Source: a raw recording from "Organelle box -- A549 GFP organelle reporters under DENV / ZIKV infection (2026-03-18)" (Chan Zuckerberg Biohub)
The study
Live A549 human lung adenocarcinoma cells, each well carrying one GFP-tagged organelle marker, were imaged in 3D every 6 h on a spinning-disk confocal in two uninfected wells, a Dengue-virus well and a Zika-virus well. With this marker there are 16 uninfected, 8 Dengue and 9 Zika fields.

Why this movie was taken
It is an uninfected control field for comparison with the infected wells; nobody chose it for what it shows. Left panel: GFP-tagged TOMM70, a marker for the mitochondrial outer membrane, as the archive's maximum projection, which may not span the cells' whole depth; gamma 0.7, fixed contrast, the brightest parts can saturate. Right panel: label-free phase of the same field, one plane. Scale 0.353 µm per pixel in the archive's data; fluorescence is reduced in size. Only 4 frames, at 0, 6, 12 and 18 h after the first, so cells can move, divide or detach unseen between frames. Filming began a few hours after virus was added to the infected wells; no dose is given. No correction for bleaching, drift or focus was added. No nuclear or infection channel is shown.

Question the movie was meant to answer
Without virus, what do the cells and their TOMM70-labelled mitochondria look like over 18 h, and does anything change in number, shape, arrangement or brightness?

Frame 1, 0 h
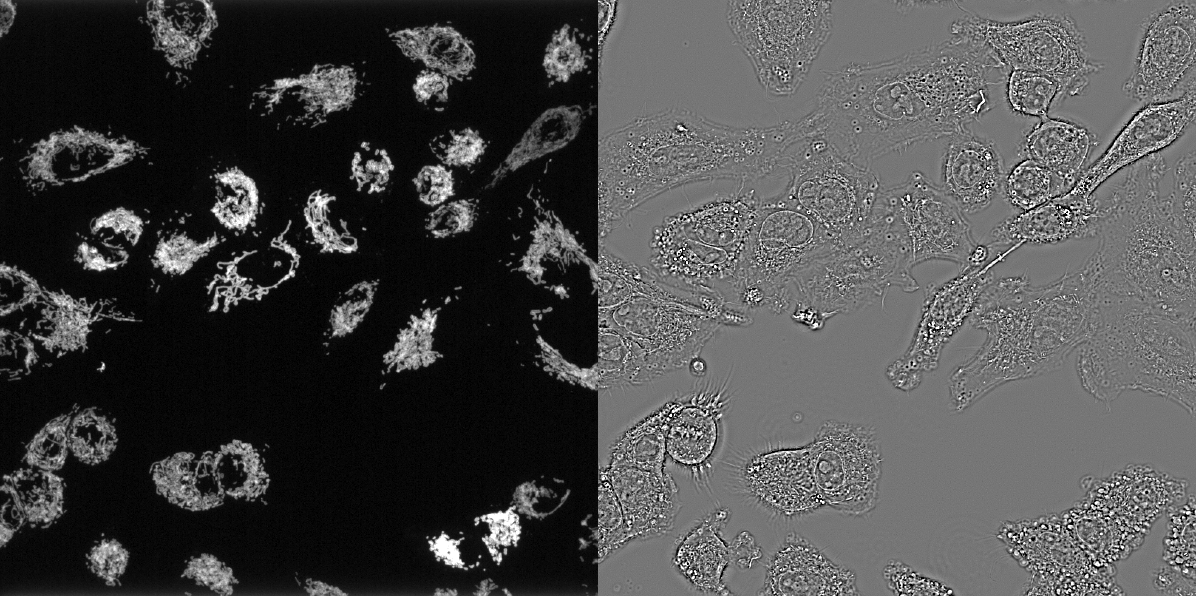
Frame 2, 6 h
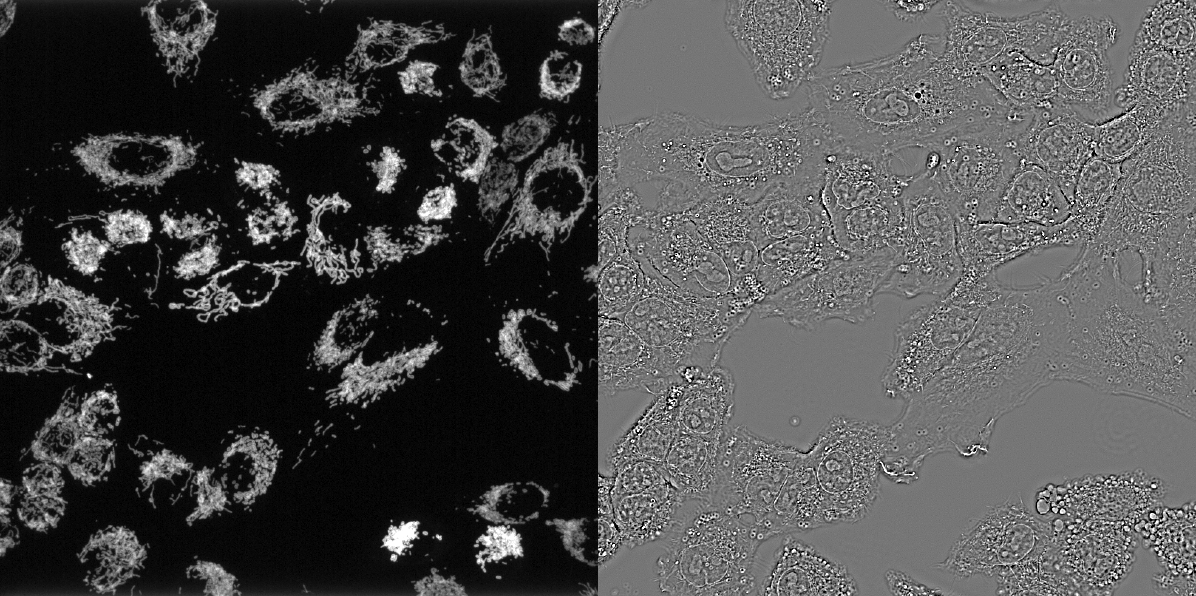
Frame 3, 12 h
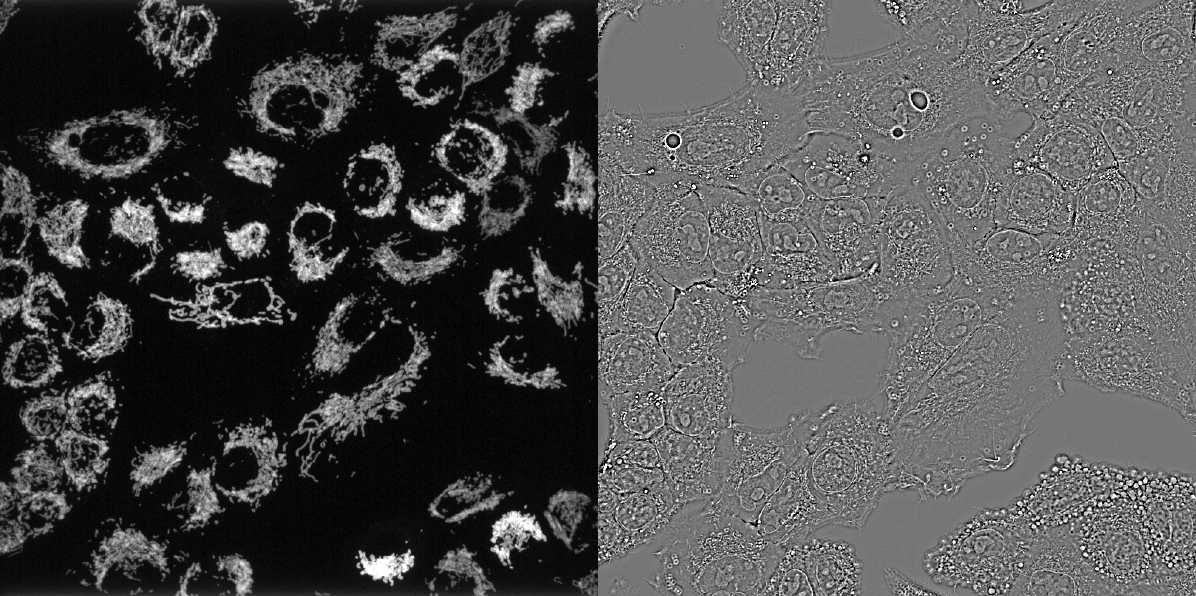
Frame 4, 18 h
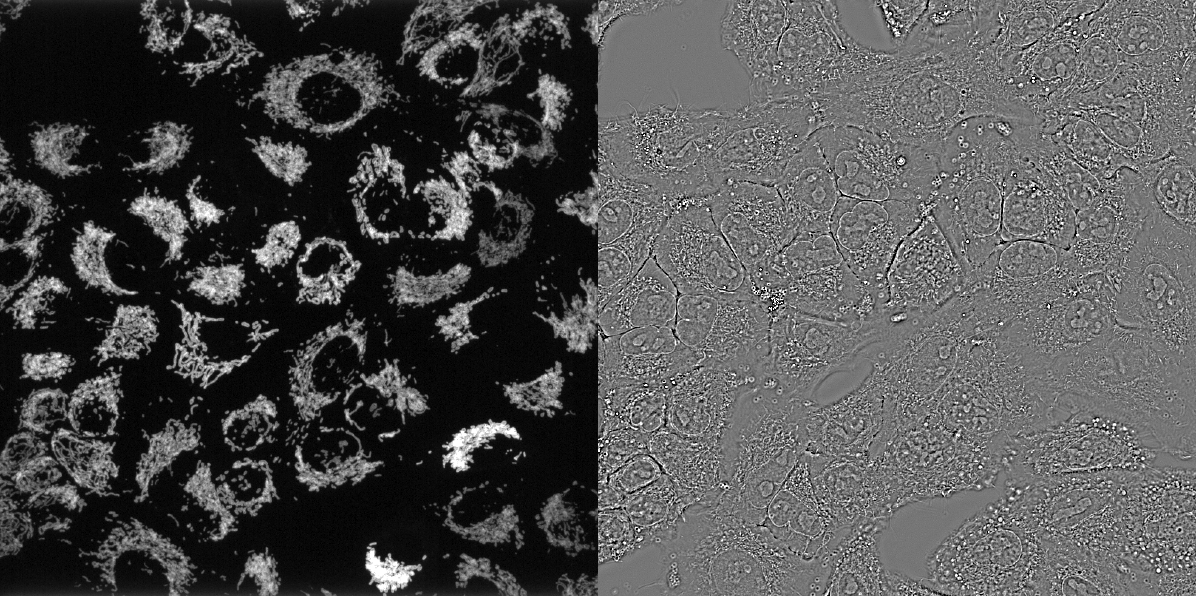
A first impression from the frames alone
One cell keeps a sparse long-tubule network for 18 h among neighbours with short, dense mitochondria. Seen: at all four times a cell in nearly the same place holds few, long, well-separated, looping or branched tubules, while touching neighbours hold compact masses of short elements. Crowding rises around it, yet the form remains. Known: tubule length reflects the balance of mitofusin/OPA1 fusion and DRP1 fission. Inference: this may be a stable cell-intrinsic state, such as low fission, a long G1/S-like hyperfused phase, quiescence or tag-related remodelling. The sparse network suggests that low mitochondrial content may go with the long form. Identity across 6 h gaps is likely but not proven.

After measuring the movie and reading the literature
One flat cell keeps long mitochondria 18 hours
In an uninfected lung-cancer culture, one flat cell at the edge of a gap shows long, well-separated mitochondria at all four time points over 18 hours, but it is not low in mitochondrial signal, and its packed neighbours cannot be shown to have shorter ones.

What cannot be settled comes first: the archive's projection hides depth, no reporter shows fusion, fission or cell cycle, and nothing was filmed between the four frames.

One uninfected A549 cell at the edge of a closing gap holds long, looping, separated mitochondria in 4 of 4 frames. The phase panel shows one flat cell there each time, so it is very likely the same cell.

The rest of the description does not hold as written. The cell is not poor in mitochondrial signal: it exceeds both compact upper neighbours in 3 of 4 frames, though not at 0 h, and a third neighbour exceeds it at 6 h. Label level varies, so signal is only a proxy for mass. Nor can packed neighbours be called short. When two or three copies of the target's own tubules are packed into a compact outline, the result has about the fill and ridge contrast of those neighbours. This overturned an earlier, looser overlay. The projection could therefore produce the contrast with packed cells. The upper-right neighbour also has long loose tubules at 0 and 6 h.

The fairer comparison is with equally spread cells. Of 54 such control segments, 0, 4, 1 and 0 have fewer skeleton pieces per length than the target at the four times. Other measures are weaker: 19 of 54 have a lower short-fragment fraction at 6 h, 10 of 54 a higher ridge contrast at 18 h, and branch length does not separate it. Segments are imperfect and repeat cells across frames.

The form and its persistence are not unique. Eight of 151 size-matched control segments meet target-like cuts, 5 of them in one field of the other well, and one Dengue segment does. The target itself meets them in 3 of 4 frames. Across 109 linked 6 h pairs, without the target, pieces per length correlate at 0.50, above shuffled pairs. Brightness and fill persist even more, so stable spreading or depth may carry part of this.

The best-supported reading is ordinary heterogeneity: a flat cell near one end of a range of connectedness. The cause is untested.

No source paper was found. The nearest paper opened reports predominantly elongated mitochondria with reduced Drp1 in A549 populations; another reports swollen mitochondria persisting over 4 h. What remains new is a single cell followed at 6 h steps for 18 h, which adds little.

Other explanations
1. Only spreading and projection; others equally long but overlapped: about 20%. For: packing the target's own tubules reproduces the compact look; ridge contrast falls with fill, rho -0.66. Against: at most 4 of 54 equally spread segments have fewer pieces; the right neighbour at 18 h has the same fill but 12 pieces against 3. It explains the contrast with packed neighbours, less well that with spread cells.
2. Different cells in turn: about 5%; phase argues against.
3. Other or artefact: about 5%. Saturation at most 13 px in the target; focus and drift would not pick one cell.
Causes inside the main reading, all untested: prolonged G1/S hyperfusion, quiescence or low DRP1 (no reporter; no division seen in 4 frames); GFP-tag remodelling (target mean intensity 0.28-0.32 is below nL/nU 0.33-0.46, and the brightest cells are clumped, checks, though the target's skeleton intensity ranks high at 0.83-0.92).
Low content goes with long form: not supported (ridge contrast against total signal rho about 0).

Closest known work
Nearest: PMC3447926 (passages opened): A549 mitochondria predominantly elongated (mean about 8 µm), reduced Drp1, shortened by Drp1-YFP. Same line and long form; differs in giving population means. Left as new: only one such cell followed at 6 h steps for 18 h.
PMC7993880 (passages opened): tubular and swollen mitochondria within single A549 cells; swollen ones persist over 4 h. Differs in concerning bulbs.
PMC3001896 (passages opened): cell-to-cell differences in mitochondrial mass from uneven segregation. Mass, not shape.
PMC3132547 (passages opened): stable membrane-potential differences between tumour subclones. Potential, not shape.
PMC4441460 (abstract only): states G1-S hyperfusion; fly cells.

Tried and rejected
First segmentation merged loops and dropped central cells. Branch length does not find the visible case. A first overlay of target copies let the outline grow and suggested overlap could not mimic the neighbours; the outline-preserving version reversed that, so the argument was dropped. The claim that neighbours' peripheral fragments are demonstrably short was dropped: too few pieces. The G1/S hyperfusion paper tried by id was not in the collection.

